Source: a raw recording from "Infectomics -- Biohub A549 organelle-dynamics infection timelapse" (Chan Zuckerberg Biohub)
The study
Live A549 human lung adenocarcinoma cells carrying fluorescent reporters are imaged in 3D over time on Mantis, a correlative label-free and light-sheet microscope, to follow organelles during flavivirus infection. With this marker, 45 fields (five wells) were filmed with Zika virus at MOI 5 and 9 fields (one well) uninfected.

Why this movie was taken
It is one infected field of that collection, not chosen for what it shows, so it may be uneventful. Left panel: fluorescence, green = SEC61B (endoplasmic reticulum), magenta = pAL17 (viral infection reporter). From general knowledge, not the record, such sensors are ER-anchored and move into the nucleus once cut by the viral protease. Right panel: label-free phase of the same field, one plane. 57 frames, 30 min apart, about 5 to 33 h after infection (taking the archive's 'hours post perturbation' as the first frame); 0.260 µm per pixel. Nine frames are empty and shown black. Fluorescence is a projection that may not span the cells' whole depth, shown at gamma 0.7 with fixed contrast; bright parts can saturate. Bleaching, drift and focus are uncorrected.

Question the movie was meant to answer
Do the ER marker, the infection reporter and cell shape change over time after Zika virus is added, and if so when and in which cells?

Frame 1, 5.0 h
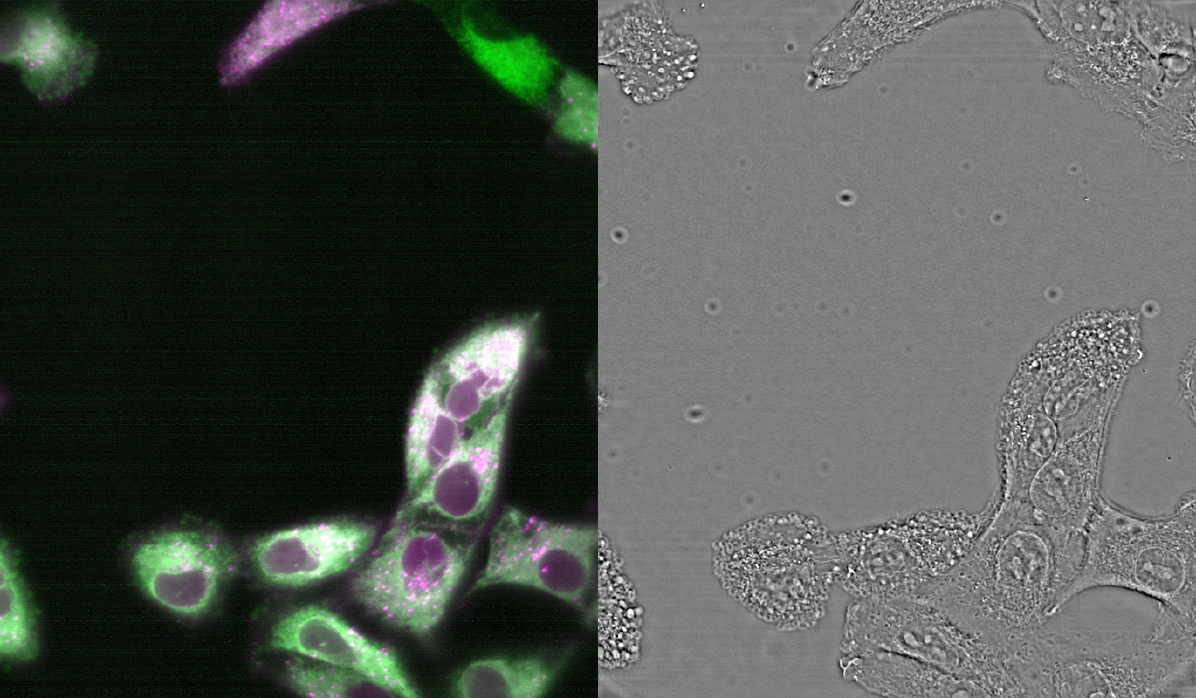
These A549 cells carry an ER network that runs from the nuclear envelope out to the cell edge. SEC61B, a subunit of the translocon that threads new proteins into or across the ER membrane, marks it as perinuclear sheets, a finer peripheral mesh and thin rims around the nuclei. Zika depends on this organelle: in other work, its polyprotein is made and cut at the ER, and the membrane is remodelled into replication compartments. pAL17 is there to report infection; if it works like similar sensors, NS2B-NS3 protease cuts it from its ER anchor and the freed part enters the nucleus.

At about 5 h the cells look intact, spread and attached in small groups beside open substrate, with clear nuclei and nucleoli in phase and no obvious rounding or blebbing. Some are packed with refractile granules, possibly lipid droplets or other vesicles. Reporter levels differ widely: one upper cell shows almost only SEC61B, its neighbour mostly pAL17. Several nuclei already hold a diffuse, moderate pAL17 signal, while brighter pAL17 overlaps the ER or sits in cytoplasmic puncta, perhaps lysosomes or aggregates. This early, the nuclear signal is probably baseline leakage, though early cleavage cannot be excluded, so a rise within each cell will be more telling than its presence.

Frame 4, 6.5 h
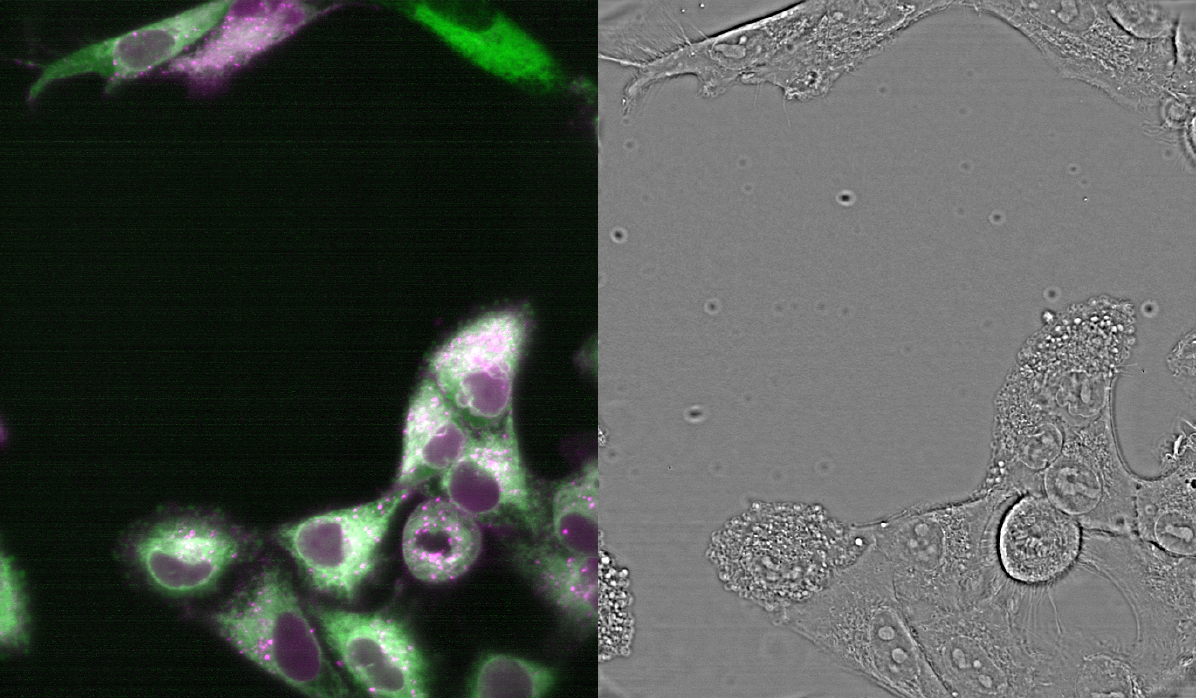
One cell in the lower group is probably entering mitosis. Its nucleus shrinks and its phase texture coarsens by 5.5 to 6.0 h while the cell is still spread. By 6.5 h it is a smooth sphere with thin fibres, probably retraction fibres, still on the substrate beside it. The nucleus-filling pAL17 is gone, leaving a dark core ringed by SEC61B and pAL17 puncta. This fits nuclear envelope breakdown, which lets soluble reporter mix into the cytoplasm while condensed chromosomes exclude it and the ER. The smooth outline without blebs argues against apoptosis; separation into two daughters would settle it. Losing nuclear pAL17 this way says nothing about viral protease.

The other cells stay motile: one at the upper left moves in, elongates and meets its pAL17-rich neighbour. Two nuclei in the upper cluster become lobed or folded and then partly smooth out, probably under cytoskeletal forces or crowding. No cell shows a clear, sustained rise in nuclear pAL17, so productive infection is not yet evident.

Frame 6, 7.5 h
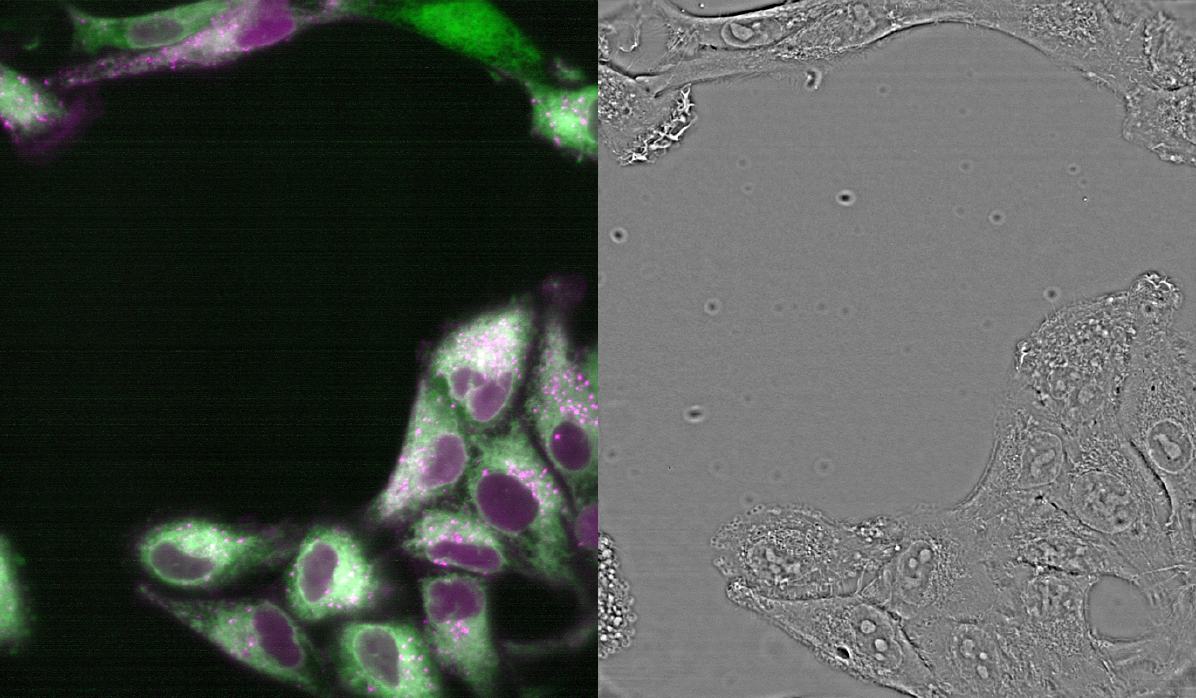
The rounded cell was in mitosis, as its two daughters now show. By 7.0 h they lie side by side with SEC61B rims around compact new nuclei, and by 7.5 h they have flattened and their nuclei have spread, one elongated and the other indented. pAL17 was already back inside both nuclei at 7.0 h. The reassembled envelopes have probably re-imported reporter that was soluble during mitosis, so this return is no evidence of protease activity. Both daughters inherit puncta, clustered beside the nuclei at 7.0 h and more scattered in the upper daughter later, as vesicles or aggregates would be.

The neighbours keep migrating: a cell on the right extends along the upper cluster behind a ruffled tip, and another with a ruffled edge enters at the upper left. The pAL17-rich cell there stretches out, and its strongly labelled nucleus comes into view, so an increase cannot be judged. The topmost cluster cell's nucleus is again deeply cleft, so its smoothing did not last. Infection is still not evident.

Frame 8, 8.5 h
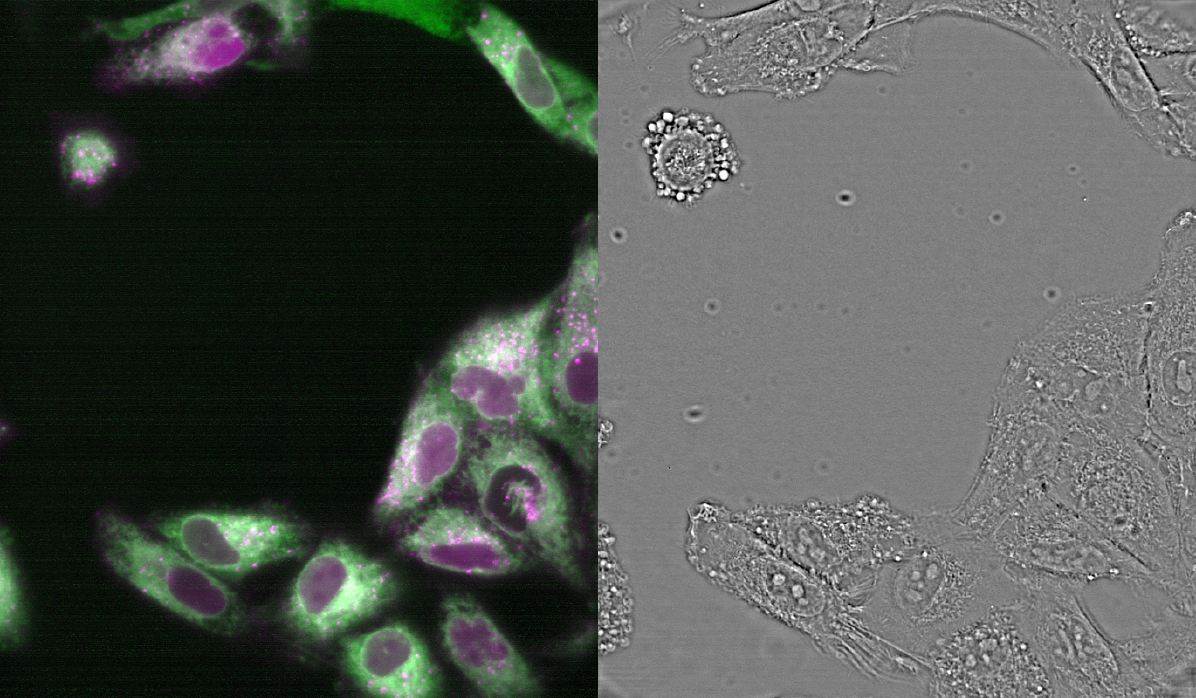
A second cell, the large-nucleus one in the upper cluster, is probably entering mitosis. At 8.0 h its nucleus still holds pAL17, but a thin ER-like line crosses it, perhaps a fold pushed into the envelope near the puncta cluster. By 8.5 h the nuclear pAL17 is gone, the phase texture is coarse, and SEC61B strands and puncta reach into a dark, C-shaped zone. Envelope breakdown would release the soluble reporter, and chromosomes arranged around a forming spindle would exclude ER. A virus-induced ER mass indenting the nucleus would not readily explain the sudden pAL17 loss. This cell is still spread, so division remains to be seen.

The ruffling cell at the upper left retracts its protrusions and becomes a rounded, isolated cell covered in blebs. A faint pAL17 halo with little SEC61B suggests cytosol-filled, ER-poor blebs. Apoptosis, detachment or blebby mitotic rounding are all possible; viral killing seems early. The pAL17-rich neighbour pulls in its tail. No other nucleus clearly gains pAL17.

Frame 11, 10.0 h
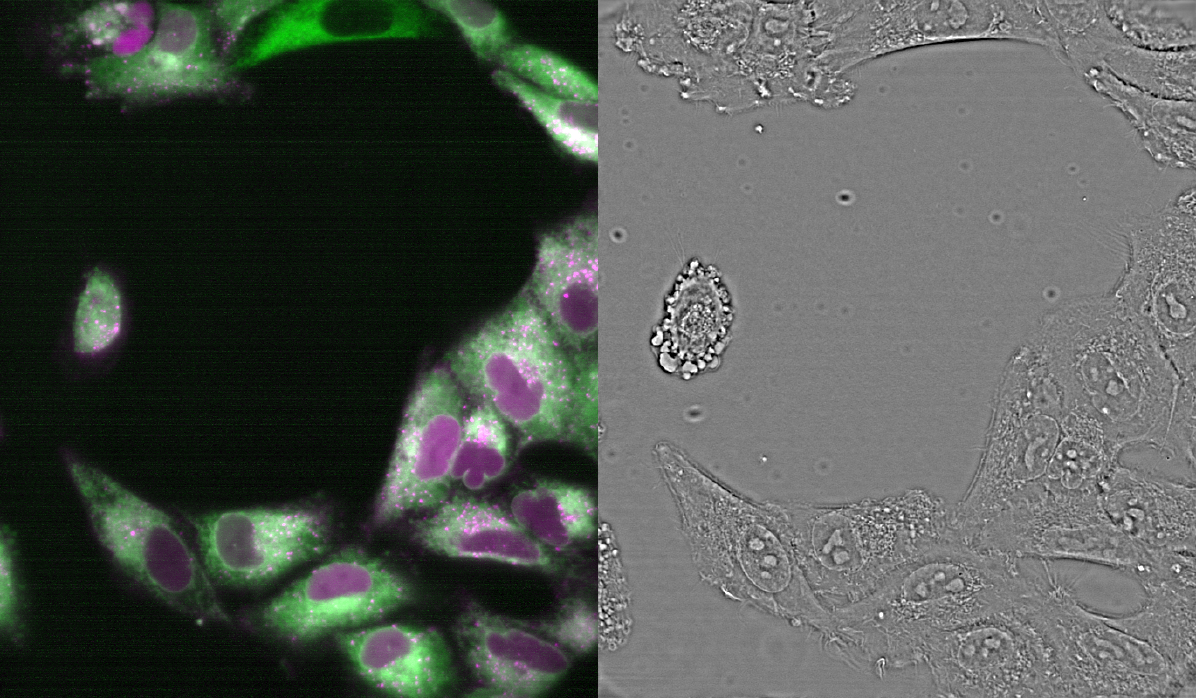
The large-nucleus cell has completed mitosis, which settles the 8.5 h reading. By 9.5 h two compact daughters sit apart in its place, each with a SEC61B-rimmed nucleus, so the envelopes have re-formed. By 10.0 h both nuclei have expanded and hold diffuse pAL17, probably re-imported soluble reporter rather than new cleavage. The upper daughter's nucleus is lobed with a small round bud, perhaps from unevenly gathered chromosomes or envelope folding in a tight space.

In cells that have not just divided, nuclear pAL17 now begins to climb, the first sign that viral protease may be cutting the sensor. From 8.5 to 10.0 h it rises by about a third in the cluster cell at the gap edge and by about a quarter in a lower-group cell, while SEC61B haze over those nuclei does not increase and the lower-left cell stays dim, so thickness or focus is an unlikely cause. A similar sensor begins to enter nuclei about 8 h after dengue infection (PMC9640912). The rise is still small and must persist.

The isolated cell is alive: by 9.5 h it has polarised, with a ruffled front and retraction fibres behind, and by 10.0 h it is blebbing again. This reversal argues against apoptosis or mitotic rounding and suggests switching between lamellipodial and bleb-rich, contractile states.

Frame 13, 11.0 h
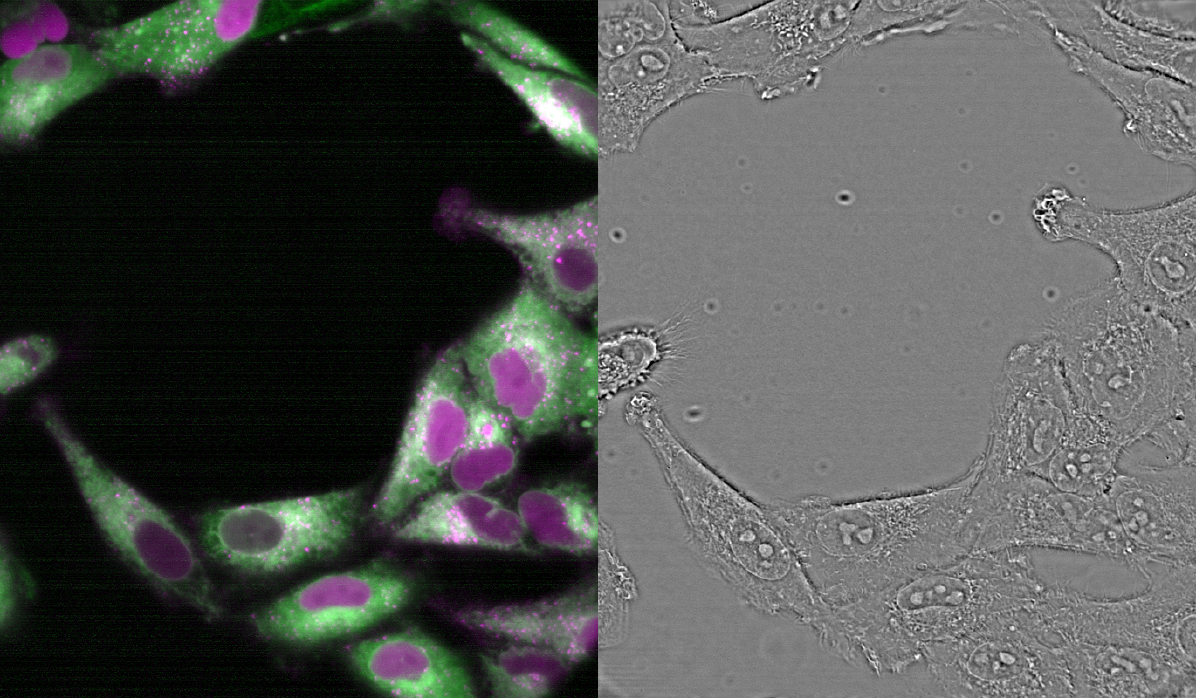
Nuclear pAL17 keeps rising in several cluster cells, which makes infection the best reading of the change that began after 8.5 h. By 11.0 h the two cluster cells beside the gap and one lower-group cell each hold about one and a half times the nuclear reporter they had at 8.5 h. Their nuclear SEC61B haze has not risen, and the right-hand cell, the gap-edge neighbour and the lower-left cell stay weak, so neither focus nor a field-wide brightness change explains it. Nuclear pAL17 only fades in uninfected cells over these hours. Protease-cut reporter accumulating in the nucleus is therefore probable.

The post-mitotic cells in the upper cluster settle back into interphase. The daughter nucleus that was lobed and budded at 10.0 h is a smooth oval by 10.5 h, so the bud was probably a lobe of the re-forming envelope rather than a separate micronucleus. In this cell, ongoing import could still account for its stronger pAL17.

Cells at the gap edge push into free space. The right-hand cell extends a narrow neck with a ruffled, pAL17-rich, SEC61B-poor tip, as actin-driven protrusion ahead of the ER would give. The isolated cell re-spreads and by 11.0 h reaches the field edge. A cell with a strongly pAL17-positive nucleus comes into view at the top, so its brightness is not a measured rise.

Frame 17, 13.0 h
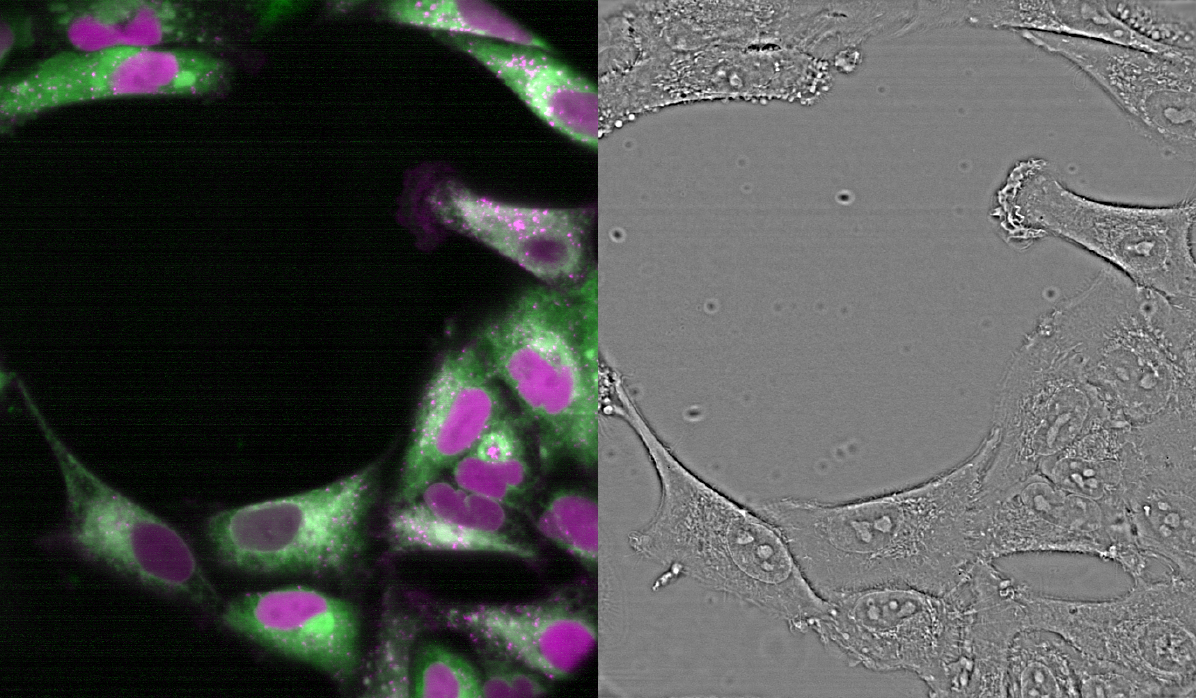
The lower-group cell beside the gap is the first to add ER remodelling to a rising reporter. Its nuclear pAL17 increases by about a third over these two hours, while SEC61B-rich ER gathers below the nucleus from about 12.0 h and by 13.0 h forms a compact, bright mass pressed against it. The upper cluster nuclei also keep brightening, and the topmost now holds about twice its 8.5 h level. The neighbour above and the lower-left cell keep weak nuclear signals, so a field-wide brightness change is unlikely. In other work, Zika concentrates ER into perinuclear compartments rich in viral proteins and double-stranded RNA (PMC10754076), and protease-cut reporter would accumulate in the nucleus. Infection is therefore probable in these cells, although viral protein itself is not imaged. A strongly pAL17-positive upper-left cell develops a similar ER focus by 12.5 to 13.0 h, but its nucleus was already bright when it came into view, so its onset is unclear.

The other cells mostly remain motile. The right-hand cell withdraws its protrusion by 12.0 h, leaving fine probable retraction fibres, then rebuilds a broad ruffle by 13.0 h without a nuclear pAL17 rise. The isolated cell re-spreads at 11.5 h, rounds up again, and largely leaves the field.

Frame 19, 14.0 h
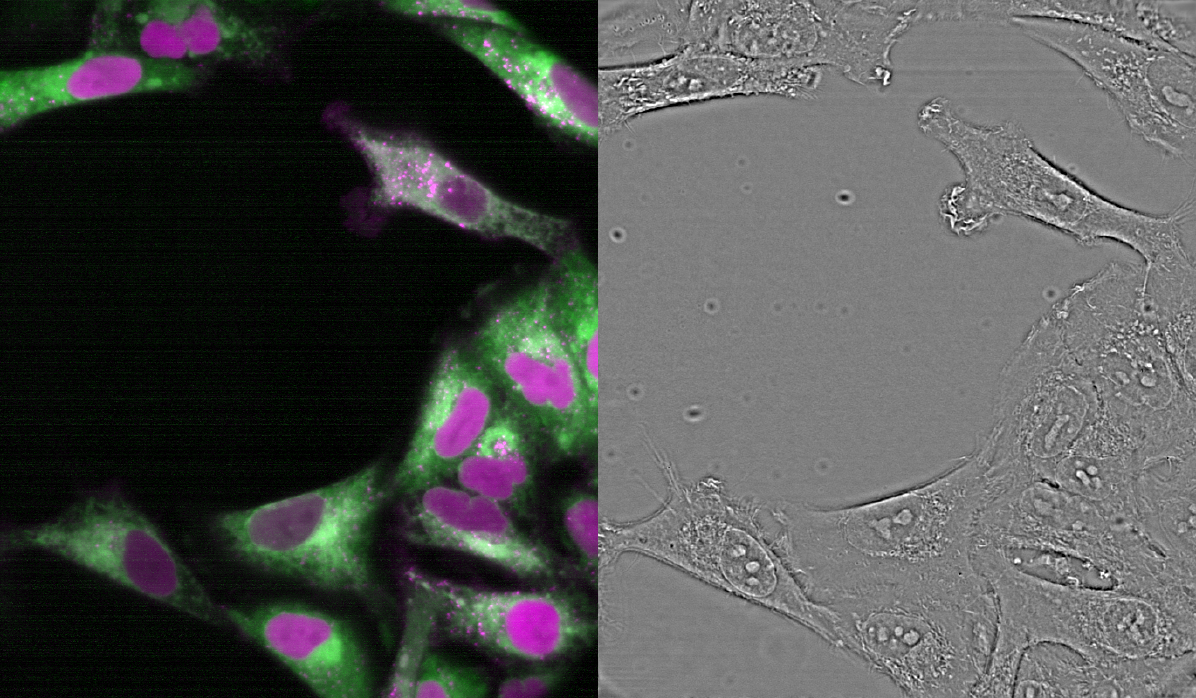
The signs of infection persist but move separately from cell to cell. The topmost cluster nucleus keeps its high pAL17, and the upper-right cell's nucleus, moderate at 11.5 h, is also gaining. In the lower-group cell, nuclear pAL17 slips slightly, and the juxtanuclear ER mass, still compact at 13.5 h, is looser and less bright by 14.0 h while the nucleus becomes indented beside it. That could be ER remodelling under way, since Zika's ER clusters move and merge in other work (PMC10754076), or ER shifting as the cell moves. The ER focus in the pAL17-rich upper-left cell has largely faded, so transient crowding or focus may have contributed there. The gap-edge neighbour also gathers more SEC61B beside its weakly labelled nucleus, so ER clustering and strong nuclear reporter need not arrive together.

The right-hand cell crawls into the gap, splitting its front by 14.0 h into two competing pAL17-positive, SEC61B-poor protrusions while its tail stays near the cluster. Its puncta gather ahead of a still-dim nucleus. The lower-left cell withdraws its long process and redirects sideways, leaving probable retraction fibres. The slit in the lower group narrows as its bordering cells spread.

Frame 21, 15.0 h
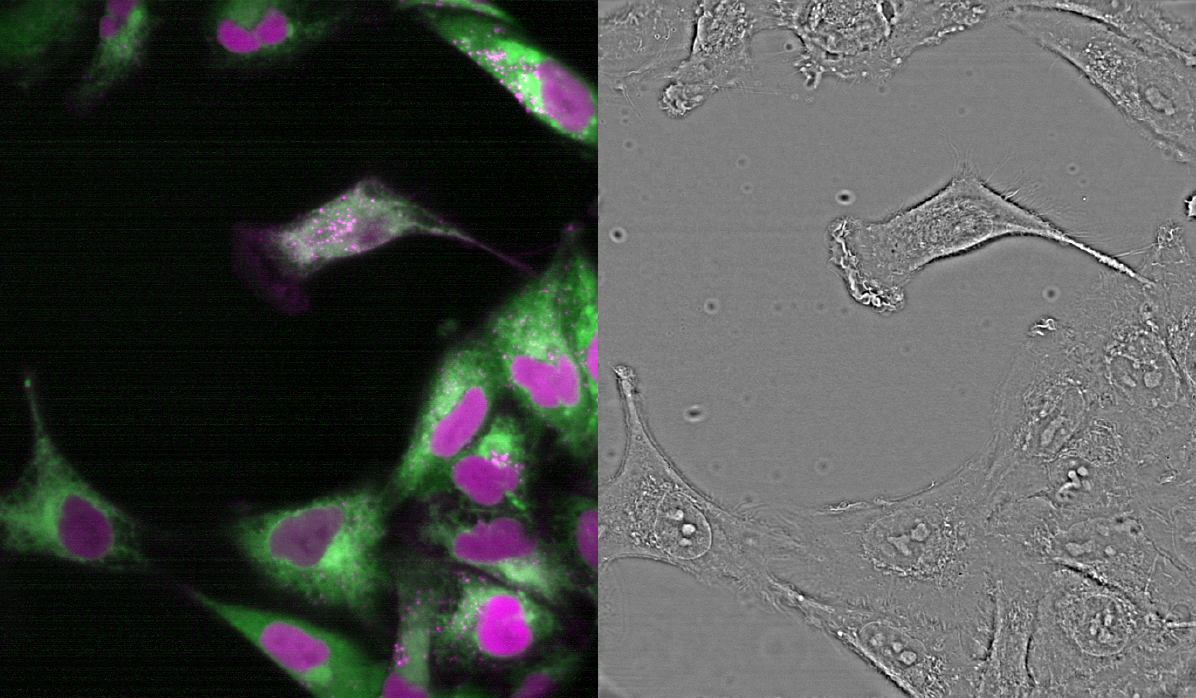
The upper-right cell now joins the probably infected cells. Its nuclear pAL17 has risen by about three quarters since 11.5 h, and by 14.5 to 15.0 h its perinuclear SEC61B condenses into two dense bodies beside the nucleus. Zika replication compartments begin as several ER clusters at once in other work (PMC10754076). The upper cluster nuclei hold their high reporter. The lower-group cell changes the other way: as it elongates, its compact ER mass disperses and its nuclear pAL17 falls to about four fifths of its 13.0 h level, still well above where it began. Spreading may thin both signals, so the drop does not exclude infection. Deeper in the group, a cell with a brightening nucleus becomes more compact, with SEC61B gathered around it; crowding, early rounding or viral ER remodelling could explain this shape.

The right-hand cell resolves its two competing fronts into one and migrates further into the gap. By 14.5 h a single ruffle leads, and by 15.0 h it has broadened into a crescent containing faint pAL17 but little SEC61B, while the rear thins to a tether still reaching the cluster. One protrusion has probably won control of actin assembly. Its nucleus remains dim. The lower-left cell sends a slender, SEC61B-containing process into the gap. The strongly pAL17-positive upper-left cell leaves view.

